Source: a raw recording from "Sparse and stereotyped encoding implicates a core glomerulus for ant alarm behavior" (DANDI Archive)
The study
The authors image odour-evoked calcium signals in the antennal lobe, the brain's first smell centre, of living clonal raider ants (Ooceraea biroi). They ask how alarm pheromones are represented across glomeruli and how alike this is between individuals.

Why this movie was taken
It is one of many recordings in which ants received alarm pheromones, general odorants or paraffin oil (negative control); this ant belongs to the one-sided alarm pheromone set. The worker (97-104 days adult; ObirOrco-QF2, 15xQUAS-GCaMP6s, ie1-DsRed) has GCaMP6s in olfactory sensory neurons, whose axons end in glomeruli; brightness rises with calcium. 3% 6-methyl-5-hepten-2-one was given from 2.3 to 7.3 s. Right antennal lobe, two-photon; nominally up is lateral and right anterior, but the picture may be rotated or mirrored. Left: fluorescence, dim planes brightened. Right: largest dF/F among planes over the first two volumes, black 0% or less to white +169%; falls are not shown. 40 frames, about 1.2 s apart, 0-47.18 s; 0.385 µm per pixel. Maximum projection of 8 of 33 planes (35-140 µm deep, 15 µm apart), so depth is lost. Sideways shifts were cancelled; depth drift and bleaching were not, and movement can cause speckle, patches or bright edges at right.

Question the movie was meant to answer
Does calcium in the antennal lobe change around this odour, and if so where, when and for how long?

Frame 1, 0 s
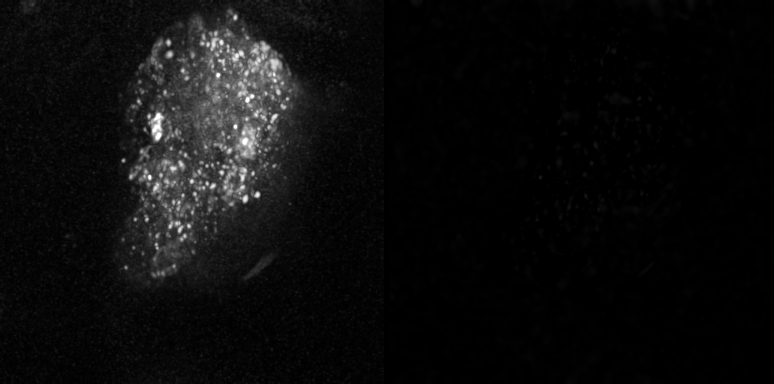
The antennal lobe is at rest, about two seconds before the odour arrives. Olfactory sensory neurons in the antenna send their axons here, and in insects generally, neurons expressing the same odorant receptor converge on the same glomerulus, a knot of neuropil where they synapse onto projection neurons and local interneurons. Clonal raider ants have roughly 500 glomeruli, so an odour could be encoded by a few of them or by a broad combination. When a receptor binds its ligand, the neuron fires, calcium enters its terminals and GCaMP6s brightens; the signal therefore reports sensory input, not the lobe's output. The experiment asks which terminals are driven by 6-methyl-5-hepten-2-one, a ketone that serves as an alarm pheromone in ants.

Resting GCaMP6s already outlines the lobe as a lobed mass of axon terminals, with dense puncta that are probably axonal swellings or clumped or autofluorescent material. These puncta alone do not indicate firing, because resting brightness also depends on how much sensor each axon holds. The dF/F map is almost empty, with only faint scattered specks and no glomerulus-sized patch. That is partly built in, since this volume helps define the baseline, so spontaneous activity cannot be excluded.

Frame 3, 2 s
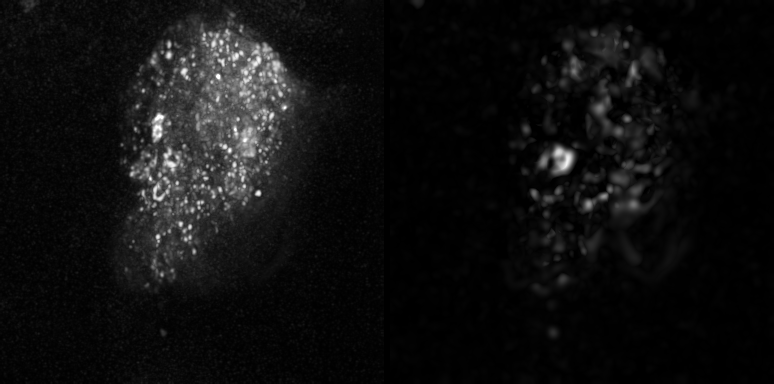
The brain shifts in depth just as the odour starts, and no glomerulus can yet be said to respond. The map was almost empty a volume earlier. This volume begins at about 2.4 s, roughly 0.1 s after the stated odour onset, which leaves little time for ketone to reach the antenna, open receptors and load sensory terminals with enough calcium to brighten GCaMP6s.

The strongest rise, close to +90%, is a compact, incomplete ring about 10 µm across, at a ring of puncta that has become brighter in the fluorescence. Sensory axons can be densest in a glomerulus's outer shell, so it may well be a glomerulus, but its appearance goes with signs of displacement: puncta are rearranged across the lobe, an elongated structure outside it has vanished, and a new spot appears beyond its edge. The ring and the weaker, scattered rises, including a branch nearer the lobe's centre, are therefore probably mostly tissue entering the sampled planes. Odour-driven calcium cannot be excluded in the ring; holding steady while the brain moves, then fading after the odour ends at about 7.3 s, would favour it.

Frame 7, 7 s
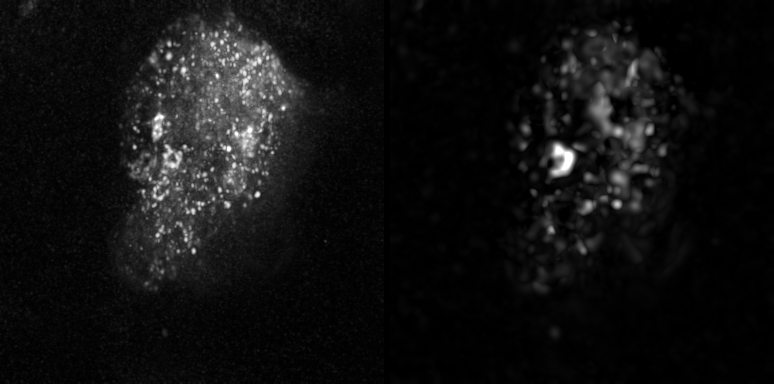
The brain is moving in and out of depth during the odour, and the ring-shaped hotspot largely follows that movement. The elongated structure outside the lobe is back, and the spot beyond its edge gone, by about 4 s; the ring weakens then and at 5 s falls to roughly a third of its 2 s level, with most scattered rises dropping too, although odour is still flowing. At 6 and 7 s the displacement returns and the ring becomes brighter than before, while a neighbouring ring of puncta fades from the fluorescence. Receptor-driven firing would not be expected to switch off and on with tissue position, so the ring is mostly tissue entering the sampled planes, although the residue at 5 s leaves room for some calcium.

A better candidate is a diffuse, glomerulus-sized patch on the opposite side of the lobe. It is first apparent at 5 s, at about +33%, when the brain is nearer its resting depth, and reaches about +60% at 7 s, about when the odour ends, with matching fluorescence only from 6 s. Sensory terminals there are probably loading calcium. Part of this early rise could still be displacement, because the same site already read about +20% when the brain first moved; growth independent of the movement would support calcium.

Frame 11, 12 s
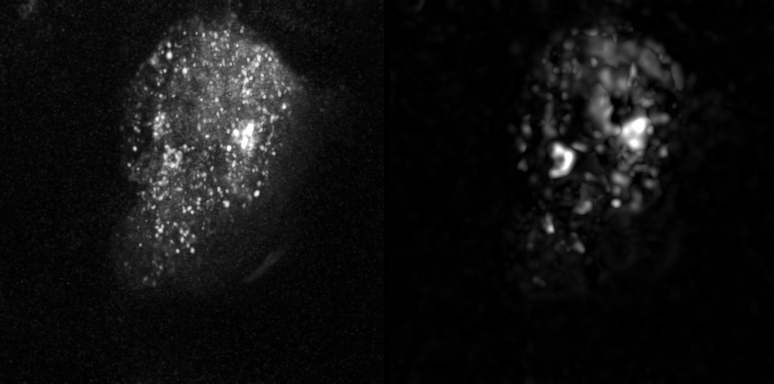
One glomerulus-sized region on the side of the lobe opposite the ring-shaped hotspot is probably gaining calcium, mostly after the nominal end of the odour. This is the patch picked out earlier. It holds its level at 8 s, strengthens through 10 and 11 s, then jumps at 12 s to about +140%, roughly 5 s after offset, with a matching brightening of its punctate terminals; it is now the strongest rise in the lobe.

Depth movement explains this less well than it explained the ring. The elongated structure outside the lobe is back from 10 s and changes little between 11 and 12 s while the patch jumps. The ring dims at 10 s and then partly recovers, so some displacement remains.

The late growth does not argue against an odour response. In a related study using this olfactometer design, the first five volumes were taken as baseline because responses had usually not begun, and peaks were read from volumes 9 to 14 (PMC11265976); the patch is climbing in volumes 9 to 11. In another trial on this ant, 4-methyl-3-hexanol drove other glomeruli from about 7 s, with the strongest peaking near 10 s. Odour arriving late or lingering is therefore likely, though delayed or spontaneous firing remains possible.

A weaker, diffuse rise at the end of the lobe farthest from its narrow lower lobe also grows without matching fluorescence, so residual depth drift is the likelier cause.

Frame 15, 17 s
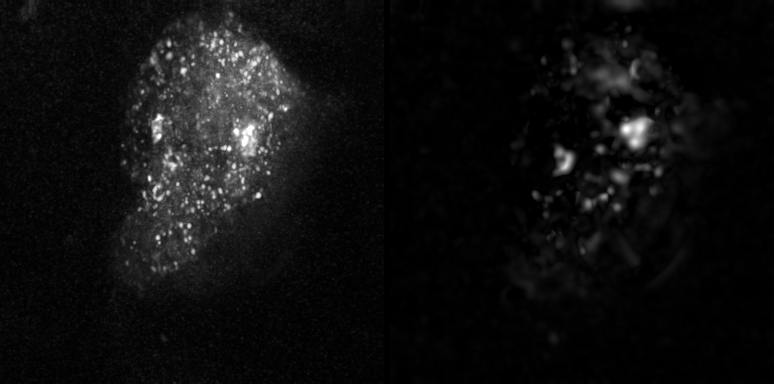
One glomerulus-sized region, the late patch opposite the ring, probably still holds raised calcium in its sensory terminals about 10 s after the odour ended. The patch dips at 13 s, recovers to its brightest at 16 s, then loses about a quarter of that rise by 17 s, settling at about +120% while its cluster of puncta stays bright in the fluorescence. The maximum at 16 s is not clean evidence of renewed firing: the elongated structure outside the lobe vanishes then, the spot beyond its edge returns and a compact spot toward the narrow lower lobe flares, so displacement probably adds to it. The level underneath still suggests continued firing, perhaps driven by lingering odour, or slow calcium clearance.

Depth movement contributes elsewhere too. The 13 s dip coincides with a brief loop of rises beside the patch and bright edges outside the lobe. At 17 s puncta rearrange across the lobe, and the ring and most scattered rises drop by about half together, as displaced tissue should. The patch survives that shift better, which favours calcium, although a broad structure could also stay within the sampled planes. The diffuse rise at the end farthest from the narrow lower lobe shrinks but persists, so its origin remains unclear.

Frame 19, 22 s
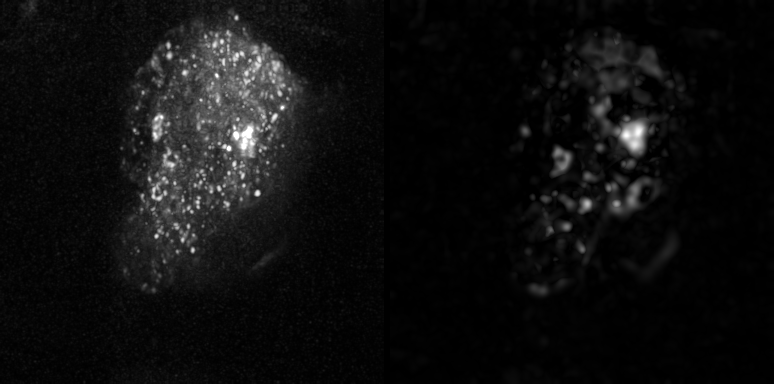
One glomerulus-sized region, the late patch opposite the ring, probably still holds raised calcium in its sensory terminals about 15 s after the odour ended. It stays close to its 17 s level throughout, and its puncta remain the brightest cluster in the fluorescence. The elongated structure outside the lobe meanwhile appears at 19 s, vanishes at 21 s and returns at 22 s, so the patch outlasts repeated depth shifts that change other tissue.

GCaMP6s unbinds calcium within seconds, so such a plateau would need continued firing or slow calcium clearance. A lasting depth offset could also produce it, and the ring's persistence at a weaker, fairly steady level suggests some offset remains.

The loop that appears toward the narrow lower lobe at 22 s, together with the elongated structure, is probably displaced tissue. The diffuse rise at the opposite end fades, then returns in a different shape nearer the edge, which makes calcium less likely there too.

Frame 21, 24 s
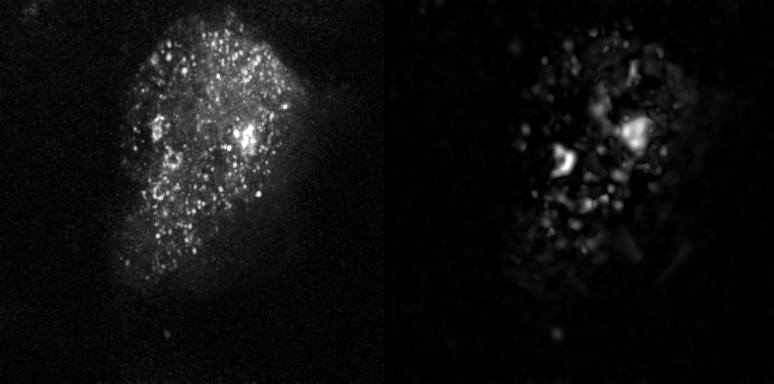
One glomerulus-sized region, the late patch opposite the ring, probably still holds raised calcium in its sensory terminals about 17 s after the odour ended. It is nearly unchanged at 23 s and only slightly softer at 24 s, while the brain shifts in depth around it: the elongated structure outside the lobe vanishes and the spot beyond its edge returns. That combination resembles the displacement at 2 s, before this patch had appeared, so a return to a similar depth does not by itself explain the patch. The match may not be exact, however, and the plateau does not show that the odour caused it.

The ring flares sharply with this same shift, with no odour flowing, which strengthens the reading that it is mostly displaced tissue. The loop toward the narrow lower lobe disappears within one volume, and the diffuse rise at the opposite end breaks into specks; neither now looks like sustained sensory firing.

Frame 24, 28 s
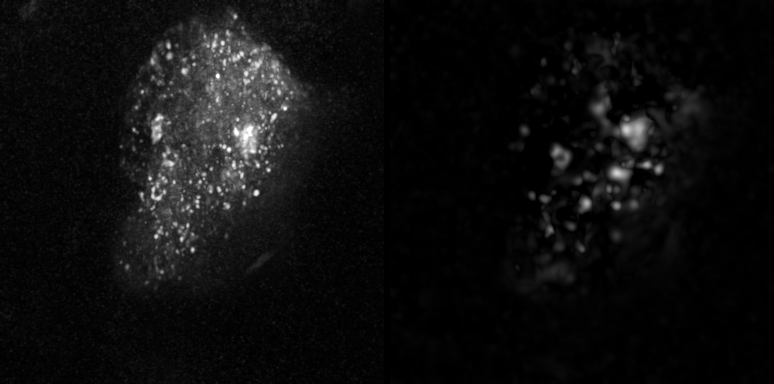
One glomerulus-sized region, the late patch opposite the ring, probably still holds raised calcium in its sensory terminals about 21 s after odour offset. It softens at 25 s, brightens at 27 s and dims again at 28 s, so a sustained decline is not yet established.

The ring behaves differently: it falls at 25 s as the elongated structure outside the lobe returns, almost vanishes at 27 s, then partly recovers. The patch is therefore strong when the ring is weakest and the brain probably nearer its resting depth, which favours calcium over a shared displacement. It does not tie that calcium to the odour.

The loop toward the narrow lower lobe reappears at 25 s, strengthens at 27 s and is gone at 28 s, while a compact spot between it and the patch brightens. Since the elongated structure barely changes over that last step, my displacement reading of the loop is less secure; brief spontaneous firing is possible, but so is a small depth shift.

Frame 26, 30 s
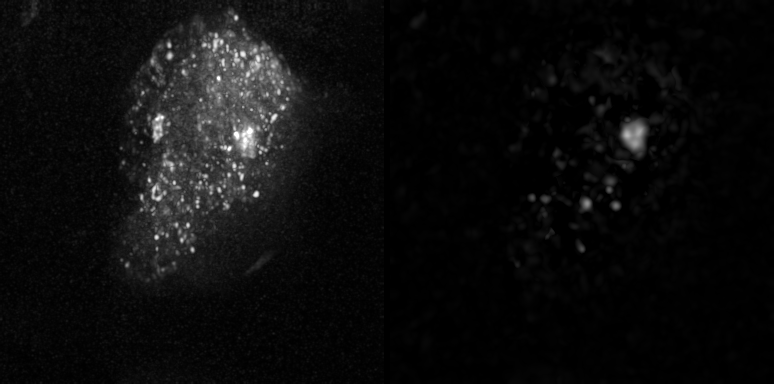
One glomerulus-sized region, the late patch opposite the ring, probably still holds raised calcium in its sensory terminals about 23 s after odour offset, and it now stands almost alone. At 30 s the ring vanishes, the branch beside the patch fades and most scattered rises drop out together, so the brain is probably close to its resting depth. The patch stays bright, as does its cluster of puncta in the fluorescence. This is the clearest separation yet from shared depth movement, although a local tissue distortion could still contribute. Its slight brightening at 29 s and softening at 30 s do not establish a decline, and such persistence long after the odour leaves its cause open.

The compact spot seen at 28 s is gone by 29 s, when the loop returns along with bright edges on the elongated structure; both are gone at 30 s. That shifts the loop back toward displaced tissue rather than brief firing.

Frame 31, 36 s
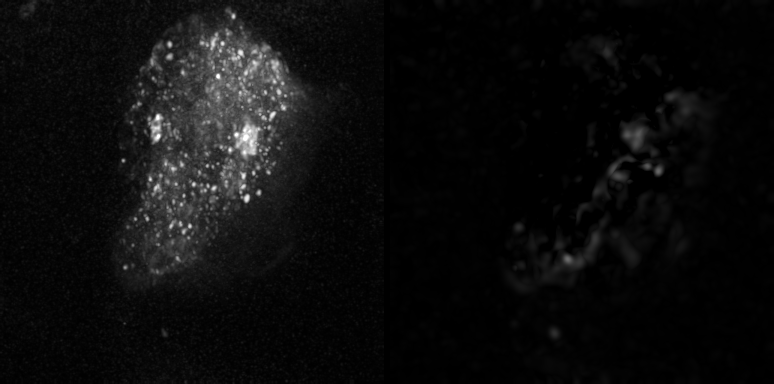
The late patch opposite the ring is losing signal for the first time over several volumes, but calcium clearance and tissue movement cannot yet be separated. The patch flares at 31 s, together with the ring and scattered rises as the elongated structure outside the lobe disappears, so much of that flare is probably displacement. At 34 s the structure is back and the ring gone, much as at 30 s, yet the patch persists only slightly dimmer. This again favours raised calcium in its sensory terminals, perhaps beginning to clear.

The steeper fall at 35 and 36 s is less secure. Puncta rearrange across the lobe, and curved, streak-like rises line its margin, as shifted tissue edges would. The patch's puncta also stay bright in the fluorescence, so its terminals may be partly displaced rather than quiet. The spot beyond the lobe's edge is now present without the ring, so the tissue shift differs from earlier ones. A return to resting depth with the patch still dim would support true calcium decline.

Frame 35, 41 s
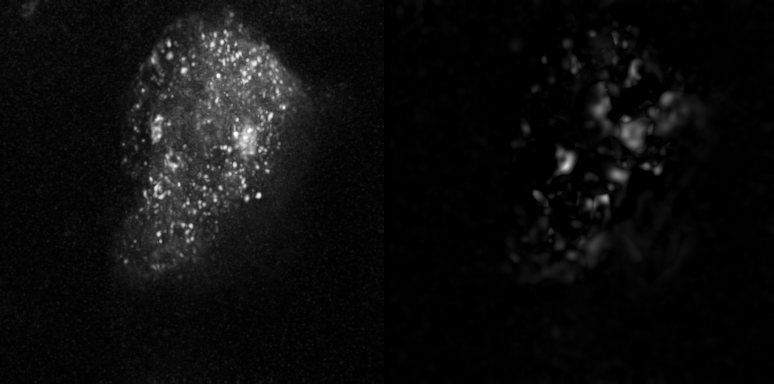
One glomerulus-sized region, the late patch opposite the ring, probably still holds raised calcium in its sensory terminals about 33 s after odour offset, but less than before. The patch regains signal at 38 s and stays between about +50% and +65% through 41 s, so part of the steep fall at 35 and 36 s was displacement. It does not return to its level at 34 s, about +78%, and is roughly half its level between 17 and 24 s, so its calcium has probably begun to clear as well; slow bleaching of the lobe adds a smaller part. At 40 s, most scattered rises drop out and the elongated structure outside the lobe is faintly visible, yet the patch is at its clearest of this interval. The tissue is probably nearer its resting position then, though the spot beyond the lobe's edge shows that the match is imperfect.

The other rises follow the movement. The branch beside the patch and the paired spots toward the narrow lower lobe fade at 40 s. At 41 s, the elongated structure vanishes, the branch returns and the ring flares, while the patch changes little. Weak sustained firing or slow clearance could explain what persists, and a lasting local distortion could contribute.

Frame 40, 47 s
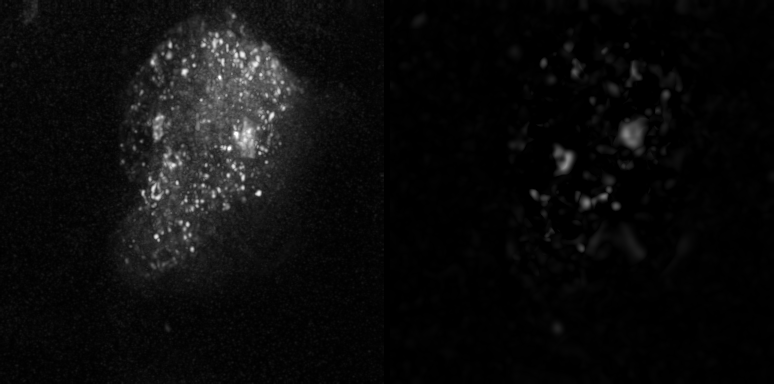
One glomerulus-sized region, the late patch opposite the ring, probably still holds some raised calcium in its sensory terminals as the recording ends, about 40 s after odour offset. It varies between about +47% and +66%, less than half its level near 24 s, so its terminals have partly cleared. At 46 s the elongated structure outside the lobe is back, the ring and the spot beyond the edge are gone and most scattered rises drop out, yet the patch and its bright puncta remain. At 47 s all of this reverses, with no odour flowing, and the patch barely changes. The ring is therefore best read as displaced tissue, and so is the loop, which appears only at 42 s.

The patch first appeared during the odour, grew mainly afterwards and then declined without reaching baseline. Its link to the ketone does not rest on this trial alone. In another trial with the same ketone on this ant, the same site brightens slowly and stays bright for tens of seconds; when 4-methyl-3-hexanol was given instead, that site stayed near baseline while other glomeruli responded. An odour response is therefore probable, with a slow, long-lasting time course that could reflect sustained firing, lingering ketone or slow calcium clearance. Paraffin oil trials would still be needed to exclude an effect of the air pulse.

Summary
Olfactory sensory neurons carry odour information from the antenna to glomeruli, where GCaMP6s reports calcium in their axon terminals, the lobe's input. At 0 s the dF/F map was nearly empty, partly because this volume helps set the baseline. A ring-shaped hotspot appeared at 2 s, too soon after odour onset to be a convincing response; it came and went with depth movement and flared again at 24 and 47 s without odour. It is mostly displaced tissue.

One glomerulus-sized patch, about 11 µm across and opposite the ring, behaved differently. It was first apparent at about 5 s, during the odour, reached +60% at 7 s and jumped to about +140% at 12 s, about 5 s after offset. Its maximum at 16 s was probably raised by movement. It held near +125% from 17 to 25 s, stood almost alone at 30 s, then fell to about +54% by 42 to 47 s. The whole lobe dimmed by roughly 15 to 20%, which explains only part of that fall. Its terminals probably gained calcium and partly cleared it.

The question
Yes, probably, in one glomerulus-sized region. Calcium rose there from about 5 to 7 s, around the end of the odour, peaked between 12 and 16 s, and stayed raised to the end of the recording at 47 s at less than half its plateau. The 30 s frame is the best evidence within this movie, because the patch reads about +88% while no other region of its size exceeds about +25%. The late growth is compatible with an odour response: a related study using this olfactometer design treated the first five volumes as baseline and read peaks from volumes 9 to 14 (PMC11265976).

Two other trials on this ant strengthen the link. With the same ketone, the same site brightened slowly, to about +110% near 27 s, and stayed bright for tens of seconds. With 4-methyl-3-hexanol, the same site stayed near baseline until late movement, although the brain moved there too, while other glomeruli rose from about 7 s and largely decayed by 30 s. No paraffin oil trial was examined, so an effect of the air pulse on this site is not formally excluded, although the hexanol pulse did not drive it. The ring nearest odour onset is unreliable. Falls are hidden and only 8 of 33 planes are shown, so silence elsewhere cannot be established.

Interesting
1. The patch outlasts the odour by about 40 s, whereas this ant's 4-methyl-3-hexanol responses faded within about 20 s of their peak. This could reflect sustained receptor firing, slow calcium clearance in these terminals or lingering ketone. Confidence that the patch contains calcium is high; that it is a response to the ketone, moderate. Paraffin oil trials, with odour concentration measured at the antenna and a calcium-independent reference signal in the same neurons, would test this.

2. Two further ketone recordings, under another subject id and possibly from one ant, each show a weaker central patch that rises late, from about 10 and 18 s, and persists. This might be the same glomerulus, but movement is present in both and the match is a guess; confidence is low. Matching glomeruli across ants in all 33 planes would help decide.

3. Depth movement recurs and begins near odour onset. It could be an alarm-related motor response or spontaneous body movement; both are guesses, since displacement also recurs without odour. Filming the ant's body during odour and control trials would test it.

